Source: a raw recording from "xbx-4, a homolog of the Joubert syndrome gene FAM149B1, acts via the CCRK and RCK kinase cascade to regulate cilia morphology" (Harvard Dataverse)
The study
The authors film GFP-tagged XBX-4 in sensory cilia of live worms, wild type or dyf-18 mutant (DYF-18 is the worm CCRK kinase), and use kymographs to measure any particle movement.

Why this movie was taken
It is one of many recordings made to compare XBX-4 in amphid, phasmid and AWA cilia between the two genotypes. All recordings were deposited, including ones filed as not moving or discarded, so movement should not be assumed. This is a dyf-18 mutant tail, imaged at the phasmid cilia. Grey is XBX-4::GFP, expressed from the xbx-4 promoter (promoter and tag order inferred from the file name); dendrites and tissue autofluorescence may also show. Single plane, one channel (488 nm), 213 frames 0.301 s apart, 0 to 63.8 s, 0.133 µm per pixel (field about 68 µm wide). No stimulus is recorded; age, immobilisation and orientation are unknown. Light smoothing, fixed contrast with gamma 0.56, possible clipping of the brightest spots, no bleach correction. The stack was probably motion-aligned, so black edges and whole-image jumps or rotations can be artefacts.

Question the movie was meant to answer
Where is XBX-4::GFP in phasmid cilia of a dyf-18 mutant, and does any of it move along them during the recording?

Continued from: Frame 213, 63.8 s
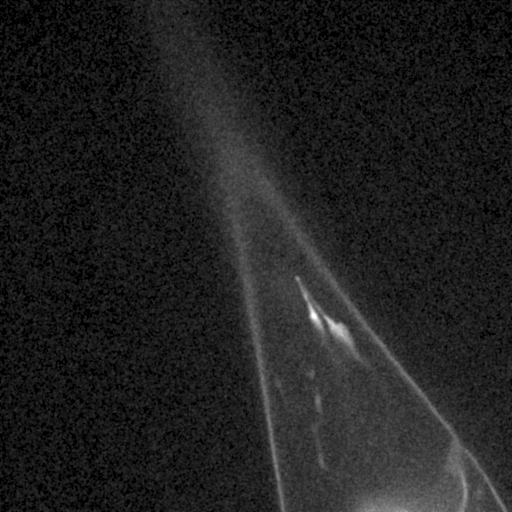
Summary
Two phasmid sensory neurons, probably PHA and PHB, end in tailward-pointing cilia, known to share one glial channel. Normally IFT motors carry cargo along such cilia, and DYF-18 helps regulate IFT and ciliary length. In this dyf-18 mutant, XBX-4::GFP stays mostly in swellings around both ciliary bases from 0 to 63.8 s. Weaker signal follows one cilium to a small tip spot about 5.3 µm from the basal core; the neighbour's thread joins it partway along.

The tip spot and a patch about 2.3 µm behind it are present throughout. Most of their apparent comings and goings, and those of the dendrites, are single-frame noise; cuticle edges keep a constant width, so focus shifts are not needed. The tip alone also swings by about 20% over seconds, brighter near 9 and 36 s and dimmer near 41 and 54 s. One brief brightening, up to 40%, runs inward near the neighbour's base at 20.2-21.1 s. The neighbour's swelling and both dendrites dim together by about a quarter, which fits bleaching and does not demonstrate release into the cilium.

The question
Partly answered. Location is clear: XBX-4::GFP lies mainly around the ciliary bases, with a dimmer pool along the cilia and at one tip. Whether the swellings are periciliary dendrite or proximal cilium is unresolved without a transition-zone marker. Two wild-type recordings of this set also have bright bases and weaker cilia, so basal accumulation alone does not require loss of DYF-18.

Kymographs of all 213 frames show no repeated train along either cilium; the event at 20.2-21.1 s is one possible inward movement. Added test spots 30% as bright as the shaft would have been found, spots of 10-15% often missed. In another dyf-18 recording of the set, XBX-4 runs repeatedly from base to tip at about 0.5-0.9 µm/s, as strongly as roughly 10% above the local signal. Loss of DYF-18 therefore does not abolish its movement, and trains that dim could be partly hidden here. One wild-type cilium also shows an outward track at about 0.9 µm/s. A few recordings cannot show what losing DYF-18 changes in frequency or speed.

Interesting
1. A small tip pool persists and fluctuates. XBX-4 may be retained where anterograde IFT ends, or the membrane there may be slightly enlarged. Two of the three other dyf-18 recordings also have a bright distal end, while the wild-type cilia fade gradually, but the sample is small. I am fairly sure the spot is real, but not of its cause. Bleaching only the tip and following recovery, with membrane and IFT markers, would separate retention, exchange and shape.

2. The two endings differ: one has a compact basal core, the other a broader swelling several micrometres long. This could reflect PHA/PHB identity, uneven expression, a mutant defect in one cell, or depth. The difference is clear here, its cause unknown. Cell-specific labels, a transition-zone marker and z-stacks in several wild-type and mutant worms would test it.

3. Signal stands about 2.3 µm behind the tip, some 3 µm beyond the basal core. It could mark cilium overlap or a local site such as the middle-to-distal segment junction. I favour overlap: the neighbour's thread joins there, and other work places overlap of the two phasmid cilia from about 3.5 µm outward (PMC5331336). Expressing XBX-4::GFP in only one phasmid neuron, with a ciliary microtubule marker, would distinguish them.

